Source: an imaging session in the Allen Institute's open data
# Brake, drink, run: visual cortex in a mouse that quit its task but kept running

Three neurons in one small patch of a mouse's visual cortex took turns when she earned a drop of water. The first fired as she braked, the second while she drank, and the third just before she ran off again. They lay in the anteromedial area, AM, where more cells followed her own actions than followed the pictures she was watching.

After 25 minutes she stopped working for water, yet she went on running and resting for the remainder of the hour. This separated things that usually come together: stopping and being rewarded, running and taking part in a task. The cortical representation of the pictures changed little when she quit. In three of the four areas imaged, it lost most of its strength when she stood still.

## The circuit and the experiment

Primary visual cortex, V1, passes signals to a ring of higher areas. The lateromedial area, LM, and the anterolateral area, AL, lie on its outer side. AM lies toward the front and the midline, where visual cortex merges with parietal cortex. In this Allen Institute session, 526 excitatory neurons were imaged together in the upper layers, 175 to 300 micrometres deep: 199 in V1, 112 in LM, 98 in AL and 117 in AM. They carried the calcium indicator GCaMP6f and were sampled about 11 times a second. "Firing" here means a calcium rise, which reports bursts better than single spikes.

The mouse, a five-month-old female, ran on a wheel with her head fixed. A natural picture flashed for 250 milliseconds every 750 milliseconds, and she earned water by licking when it changed. She knew the eight pictures from 34 earlier sessions. About 4% of flashes were omitted. Five minutes of blank grey screen came before and after the task, and a repeated film clip ended the session. All measurements below come from this one session; other work is marked as such.

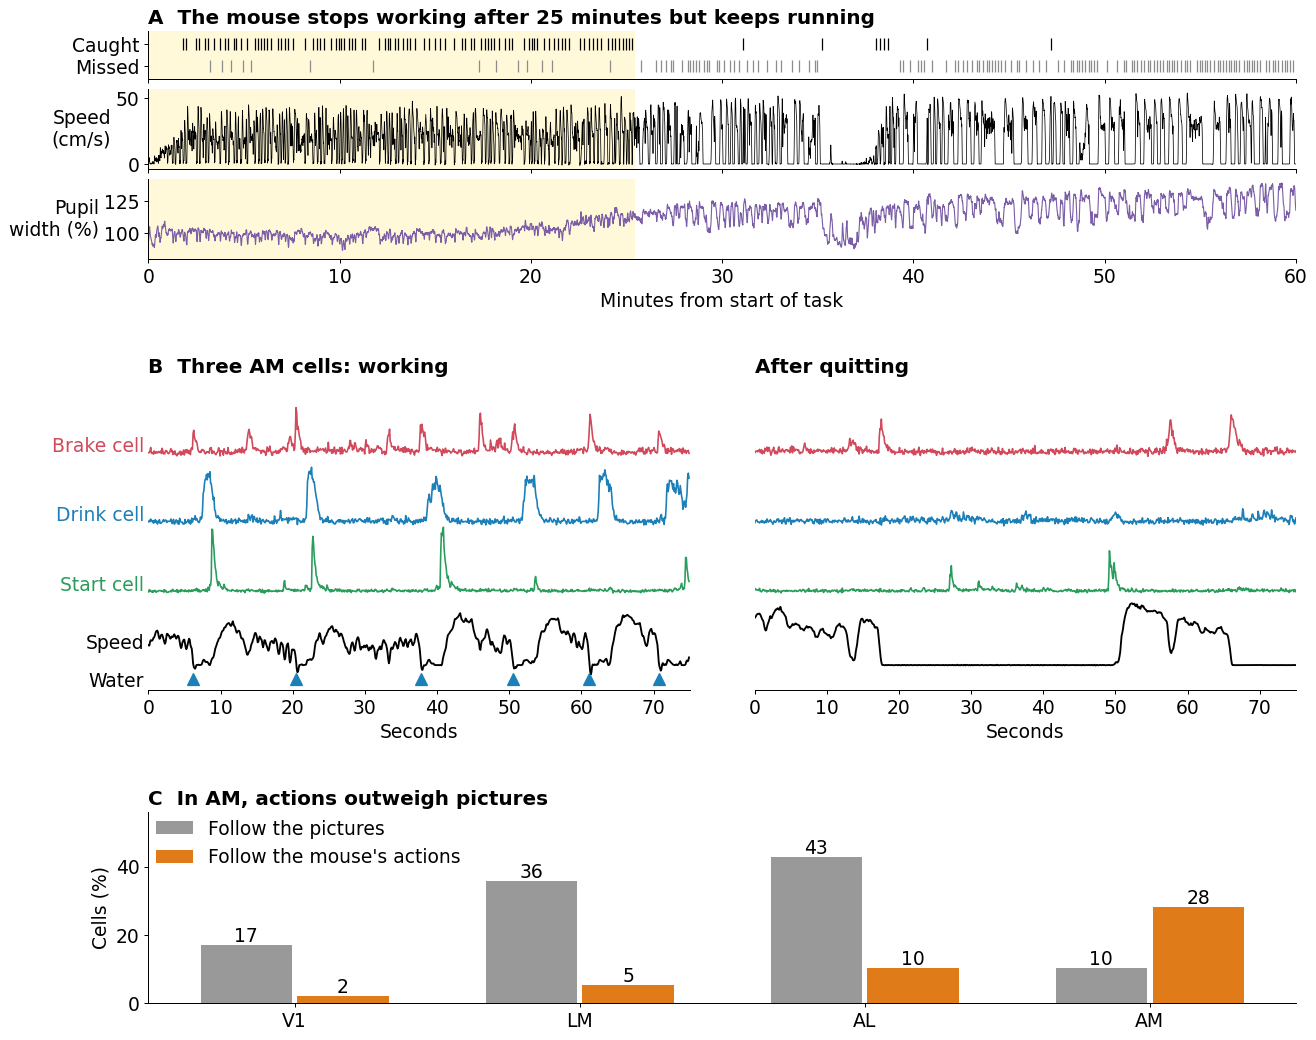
For 25 minutes she caught 95 of 109 changes, typically licking within 0.28 seconds (panel A). She braked to drink and set off again about 3.3 seconds after the reward. Then, having earned about 0.7 millilitres, she quit, and caught only 8 of the remaining 139. The spout still registered some 1,900 contacts, but they bore no relation to the flashes and most came during fast running, so many may not have been licks.

She showed little sign of drowsiness. She now ran for half the time rather than three quarters, but her typical running speed rose from 24 to 33 centimetres per second, and her pupil during running was 24% wider than before. Runs of about 13 seconds alternated with rests of about 10.

## AM cells follow the animal more than the screen

The four areas divided their activity differently (panel C). The pictures accounted for more than 5% of a cell's fluctuations, judged on held-out data, in 17% of V1 cells, 36% of LM cells, 43% of AL cells and only 10% of AM cells. Behaviour, meaning running, starting, stopping, licking, drinking and pupil size, reached the same mark in 2%, 5%, 10% and 28%. AM was the only area where behaviour won. Its behavioural cells were commoner at 300 micrometres (27 of 78) than at 175 (6 of 39).

Movement of the brain under the microscope does not explain this. With everything that image motion could predict set aside, 22% of AM cells still qualified, against about 3% or fewer elsewhere. Nor did AM simply give cleaner signals. Among the cells with the clearest signals, 29 of 57 qualified in AM and 2 of 44 in V1.

Other work has found that AM neurons carry both visual and choice information, and that some respond to touch (eLife, 2026, PMC13537763). The likely reason is its position, where visual input meets input from areas concerned with the body and with action.

## Separate cells mark braking and drinking

Nineteen AM cells gave a strong, brief response at a stop, during drinking or at a start. Only a few cells did so in AL and LM, and none in V1. The three clearest, traced in panel B above, all lay in the shallower AM field. They show how precise these signals can be; most of the others were less reliable.

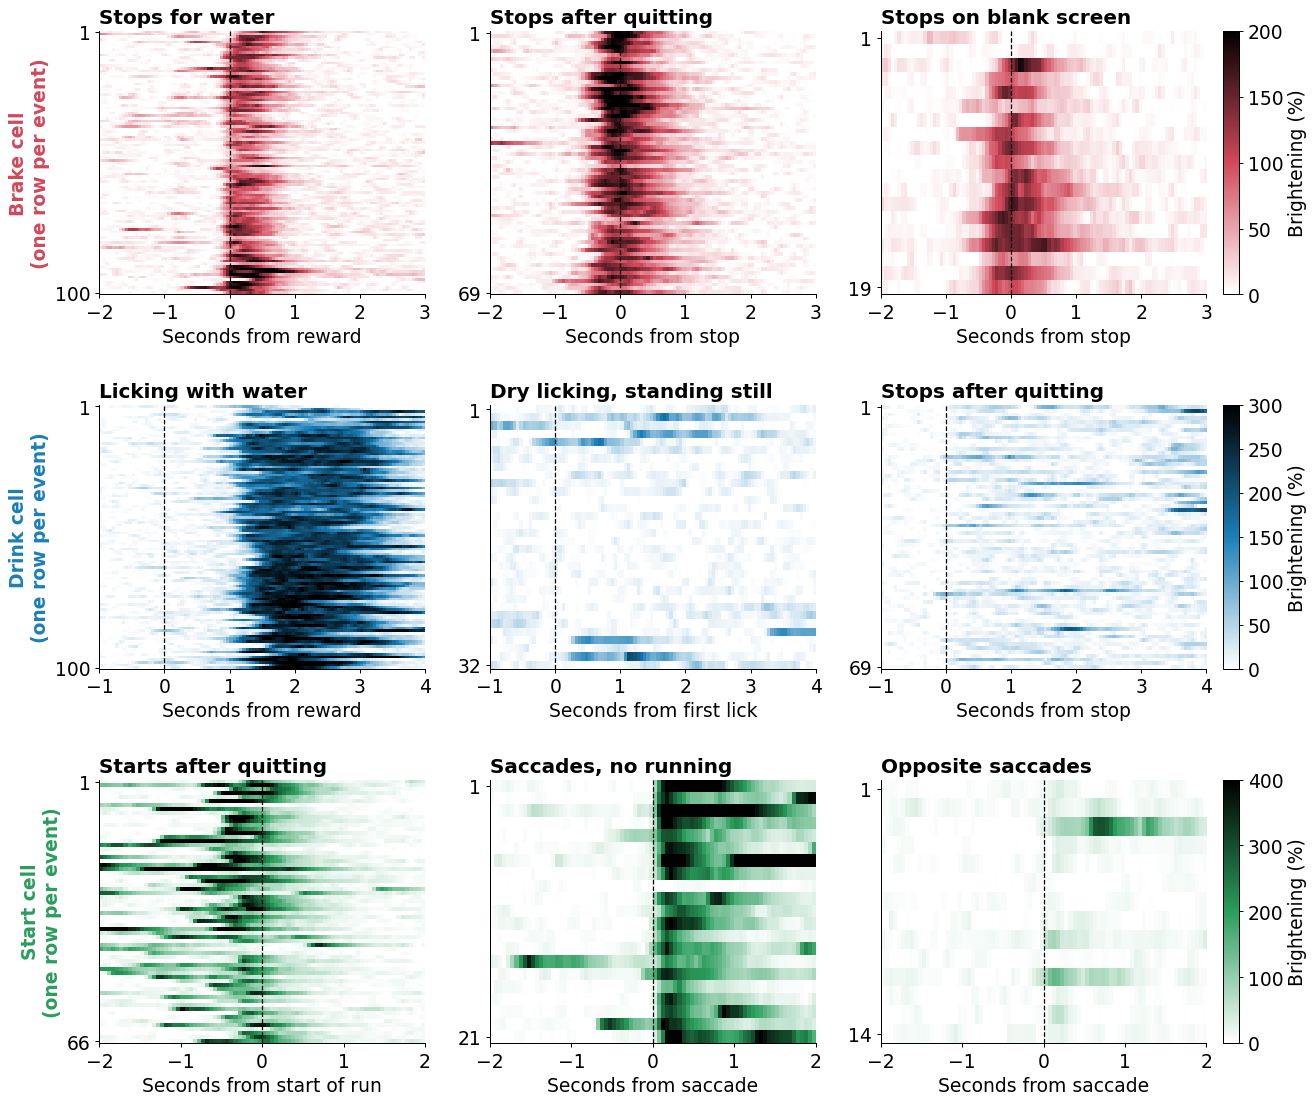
The brake cell (top row) could have passed for a reward cell, since it fired at 98 of the 100 rewards, five of them free, given while the mouse was working. But after she quit it fired at all 69 unrewarded stops, and it fired at 17 of 19 stops in front of the blank screen. Its fluorescence typically rose by 120 to 160%, while the surrounding tissue brightened by about a tenth. At unrewarded stops it reached half its peak 0.4 seconds before the wheel came to rest, but about half a second after the slowing began. It therefore seems to report braking that is already under way, perhaps from signals arising in the limbs.

Not every stop was the same to AM. Of eight cells that marked unrewarded stops, seven also marked stops on the blank screen, but only three marked stops for water.

The drink cell (middle row) fired after all 100 rewards. It came on 1.2 seconds after the water arrived and stayed on until about 3.4 seconds, more than tripling its brightness. Standing still was not enough, for it responded after only 9 of the 69 unrewarded stops. It also responded in only 5 of 32 bouts of dry licking at rest, although that licking was slower and came almost entirely from one three-minute episode. Four other AM cells were active in the same part of the pause. The delay is long for a signal that water has arrived. Swallowing, or a change of posture during drinking, is a better guess, especially as the drink cell was also weakly active just before unrewarded runs.

## Cells that seem to predict a run mostly follow the eyes

The start cell (bottom row) fired at 64 of 66 spontaneous starts, and on average reached half its peak about half a second before the run. That looks like a plan to move. However, the eye made a rapid jump, a saccade, around 99 of 124 starts, typically 0.4 seconds ahead of the run, and the cell was tied more closely to the eye than to the wheel.

When the eye made the same jump and no run followed within two seconds, the cell fired on 20 of 21 occasions. It responded to only 4 of 14 jumps in the opposite direction, mostly weakly. It reached half its peak about a tenth of a second after the saccade, probably too late to have commanded it. It needed no picture: on the blank screen it answered 45 of 47 saccades in its preferred direction and 3 of 55 in the other.

Seven of the nine AM cells that marked starts also responded around saccades without running. Strong responses of this kind occurred in 12 AM cells, against a handful in LM and AL and hardly any in V1. The eye is not the whole story, because the group kept most of its response at the few starts with little eye movement.

A large survey has found saccade-responsive neurons to be relatively common in AM and AL, and it points to the pulvinar, a thalamic nucleus, as a source of non-visual saccade signals (King and colleagues, 2023). Saccades in head-fixed mice also accompany attempted head turns (Zahler and colleagues, 2021). These cells may therefore receive a copy of an orienting movement of eyes and head. The edges of the screen sweeping across the retina remain a possible visual cause.

## The picture code survives quitting and fades at rest

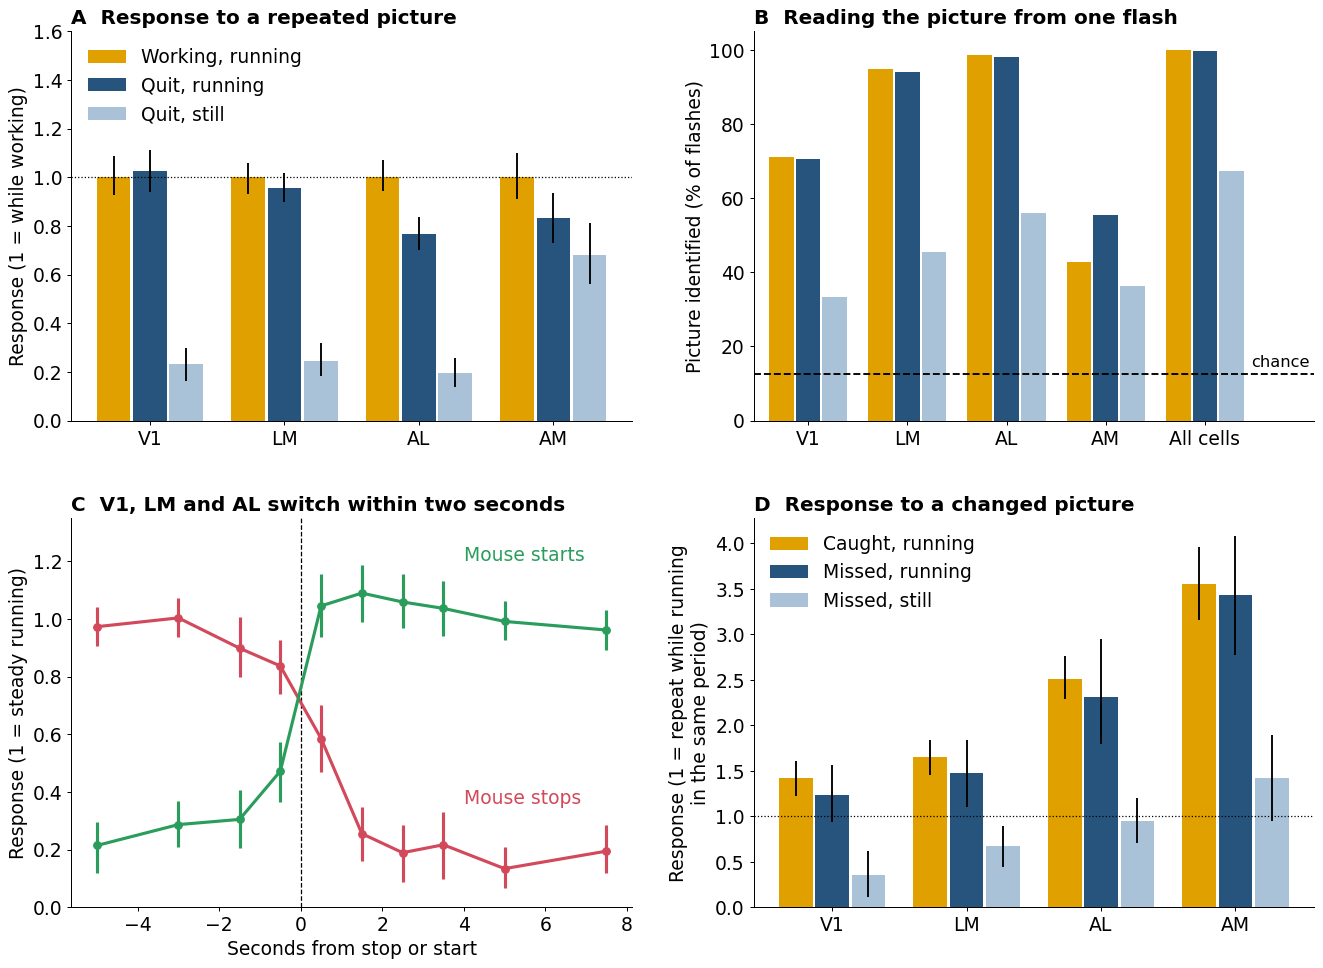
Cells that responded during the flash went on doing so after the mouse quit, provided she was running (panel A). Their responses to repeated pictures were 102% of the working level in V1, 95% in LM, 77% in AL and 83% in AM.

Standing still had a far larger effect in V1, LM and AL. Compared with running in the same part of the session, responses in each fell to about a quarter. AM was the exception: its few picture cells kept about 80% of their response, and by some measures all of it.

Information was lost as well (panel B). During running, the population's response to a single flash identified the picture more than 99% of the time, both before and after she quit. At rest it did so 67% of the time, where chance is 12.5%. A set of 95 LM cells fell from 94% to about 45%. The same number of V1 cells fell from 71% to 33%, so in these fields V1 was a poorer witness than LM in either state.

The switch was fast (panel C). Across V1, LM and AL, responses to preferred pictures fell by about 40% in the first second after a stop and were down to a quarter in the next. By then the pupil had completed less than half of its constriction. Responses began to recover in the second before a run and were at full strength as soon as it began.

Pupil size itself was a poor guide. The resting pupil late in the session was wider than the running pupil during work, yet the responses were much smaller. The cells are unlikely to have slipped out of focus, since their baseline brightness differed by only about 2% between states. Gaze may account for a part, because at nine stops in ten the eye jumped to a different position. Resting responses were 22% of running responses overall, and 38% on the 62 flashes when the eye was in its running position. Responses also halved during the drinking pauses, when gaze moved little and the mouse was still engaged.

Running is known to amplify visual responses (Niell and Stryker, 2010), though not everywhere: in AM, activity often falls with running speed (Christensen and Pillow, 2022). One proposed route for the amplification is that VIP interneurons, recruited by running, suppress other inhibitory cells and so release excitatory ones (Fu and colleagues, 2014), although later recordings show that this account is incomplete. What stands out here is the size of the effect in V1, LM and AL, roughly fourfold, beside the small effect of abandoning the task. Some fast signal linked to movement, or to the arousal that comes with it, seems to set how strongly these cells respond.

## Higher areas signal changes that the mouse ignores

A changed picture drove cells harder than a repeated one, and the advantage grew from V1 to the higher areas (panel D). For changes the mouse caught, the response was 1.4 times the repeat response in V1, 1.7 times in LM, 2.5 times in AL and 3.6 times in AM. In the first 170 milliseconds the advantage was similar everywhere, 1.5 to 1.8 times. The areas parted afterwards, when AL and AM cells cut short their response to a repeat but kept responding to a change. Adaptation could explain the shared early part, since a new picture arrives through rested synapses. The later part may reflect recurrent or feedback excitation in the higher areas.

Much of this signal needed no participation. For the 41 changes that she ran past after quitting, the ratios to repeats from the same period were 1.2, 1.5, 2.3 and 3.4. The activity patterns learned from the working period identified the new picture in all 41. The higher areas had registered these changes, so the failure to lick probably arose elsewhere, perhaps in circuits that weigh whether water is worth the effort. Another 70 missed changes came while she stood still, and drew responses less than half as large.

AM also carried a signal that went with the act of responding. For the first 170 milliseconds its response to caught changes was no larger than to those missed while running. After that, as the mouse braked and began to lick, it was nearly twice as large. AL showed a similar late difference, but its late responses to repeats had fallen by about as much. AM's response also rose about 1.4-fold when the mouse licked at an unchanged picture, again only late, while V1 and LM responded much as usual. The timing suggests that this extra activity accompanies the action rather than triggers it.

## Many cells fire after the picture has gone

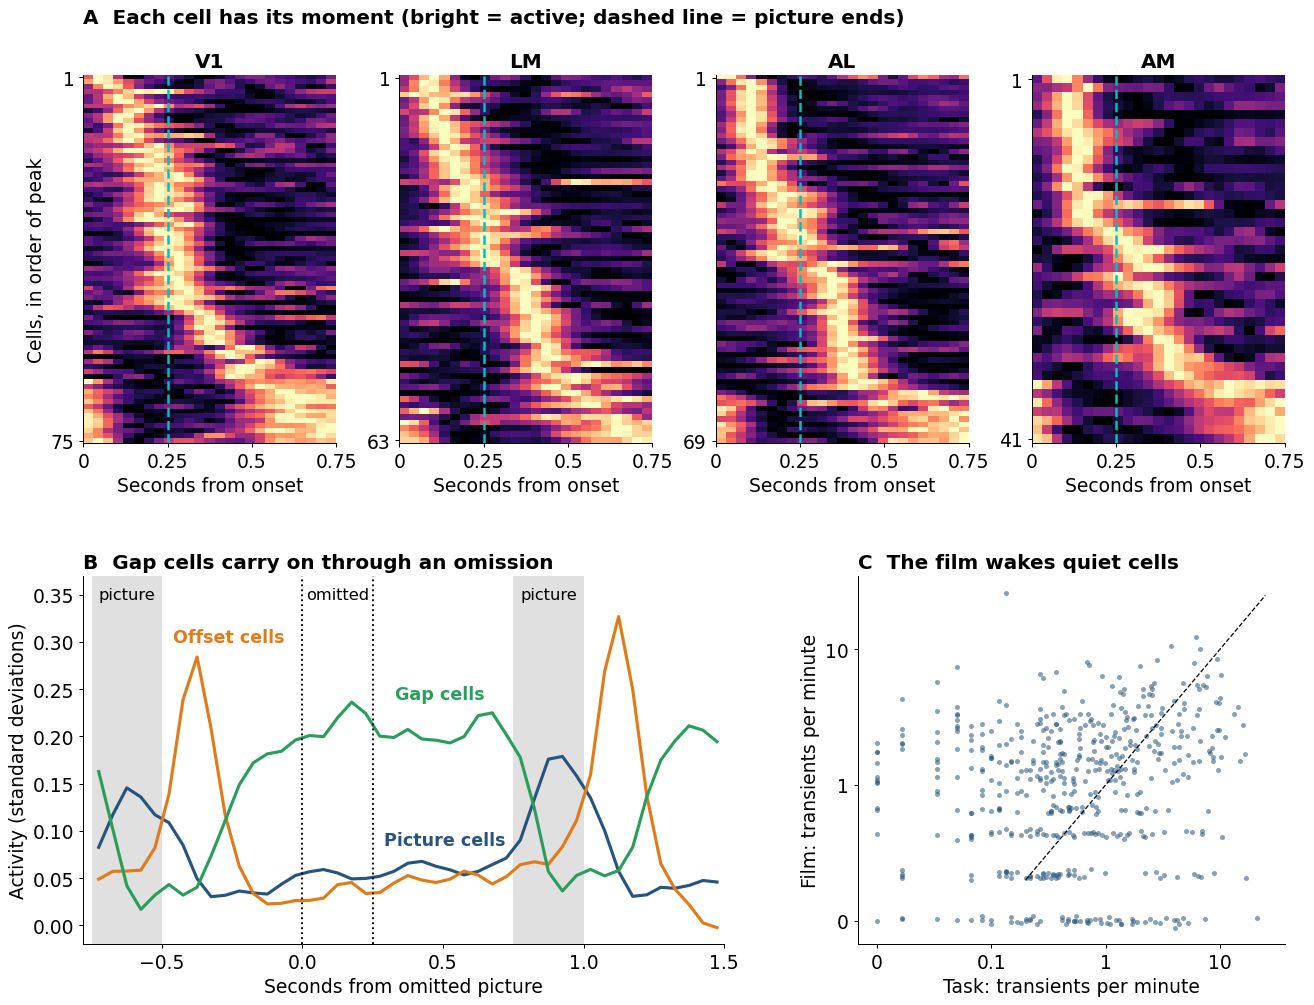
Nearly half the cells, 248, had some reliable activity locked to the flash cycle, and together they covered the whole of it (panel A). Each kept its place: 97% peaked within a tenth of a second of the same moment in separate halves of the trials. Of these cells, 145 peaked during the picture or just as it ended, 61 shortly after it vanished, and 42 late in the grey gap.

The picture cells did not peak in the order of the anatomical hierarchy. Those in LM, AL and AM typically peaked about 155 milliseconds after onset. Those in V1 built up until about 255 milliseconds. The tissue around the V1 cells began to brighten at about the same time as elsewhere, but climbed more slowly. The higher areas appear to emphasise the onset, perhaps by drawing on thalamic inputs or on faster V1 cells than those sampled here.

Offset cells made up 21% of all cells in AL and 17% in LM, against 6% in V1 and 9% in AM. They peaked 100 to 150 milliseconds after the picture disappeared, and typically responded a fifth as much or less while it was on. They were selective: in about half of them, no other picture evoked even half the best response. For a cell with a suitably placed receptive field, the removal of a bright patch is much like the arrival of a dark one, which could explain this. Rebound from inhibition is another candidate.

Gap cells climbed between flashes as though expecting the next one. When a flash was omitted they stayed on, creeping up by about a fifth with no burst at the expected moment, until a real picture shut them off (panel B). They were also about as active during minutes of blank screen as during the task, at two to three calcium transients a minute. Picture cells managed 0.2 on the blank screen against 1.3 in the task. Gap cells are thus most simply read as cells that are active on grey and inhibited by pictures. Fewer than 2% of all cells rose significantly above their preceding level during an omission. Electrical recordings in the same task likewise found a continuing ramp in visual cortex, but no response timed to the missing picture (Science Advances, 2025, PMC12094227).

## Cells that are quiet in the task respond to a film

Large calcium transients were rare. During the task the median cell produced about one every two minutes, typically brightening by 55%. About 2% of cells produced one in any flash cycle, and the busiest tenth of the cells produced 52% of them all. AL was the most active area, with a median of 1.1 a minute against 0.4 in V1.

This inequality depended on what was shown. The film doubled the median rate, to 1.2 a minute, even though the mouse ran for only a quarter of it. The population's total rose by only about a tenth, so the film mainly spread activity over more cells, and the share of the busiest tenth fell to 35%. Of 154 cells that had produced less than one transient every four minutes in the task, 82 responded at repeatable moments in the film. A cell's activity in the task said little about its activity in the film (panel C). The rank correlation was 0.17, compared with 0.84 between an equally short stretch of the task and the rest of it.

Many quiet cells were therefore working visual neurons that the eight still pictures failed to drive. Familiarity may have quietened them, since familiar pictures are known to evoke less activity than new ones in this task (Garrett and colleagues, 2020). The film also added motion and variety, and this session cannot separate those causes.

## How far this goes

Each area was sampled at one location in one mouse, so differences between areas could partly reflect which piece of the visual field each patch served. Quitting happened once and is entangled with time and with thirst, and long rests came almost only after it. Within those limits, LM and AL held a nearly perfect record of the picture whenever the mouse ran, whether or not she used it. AM combined a weaker record with a strong signal of change and with cells that reported what her body and eyes had just done.

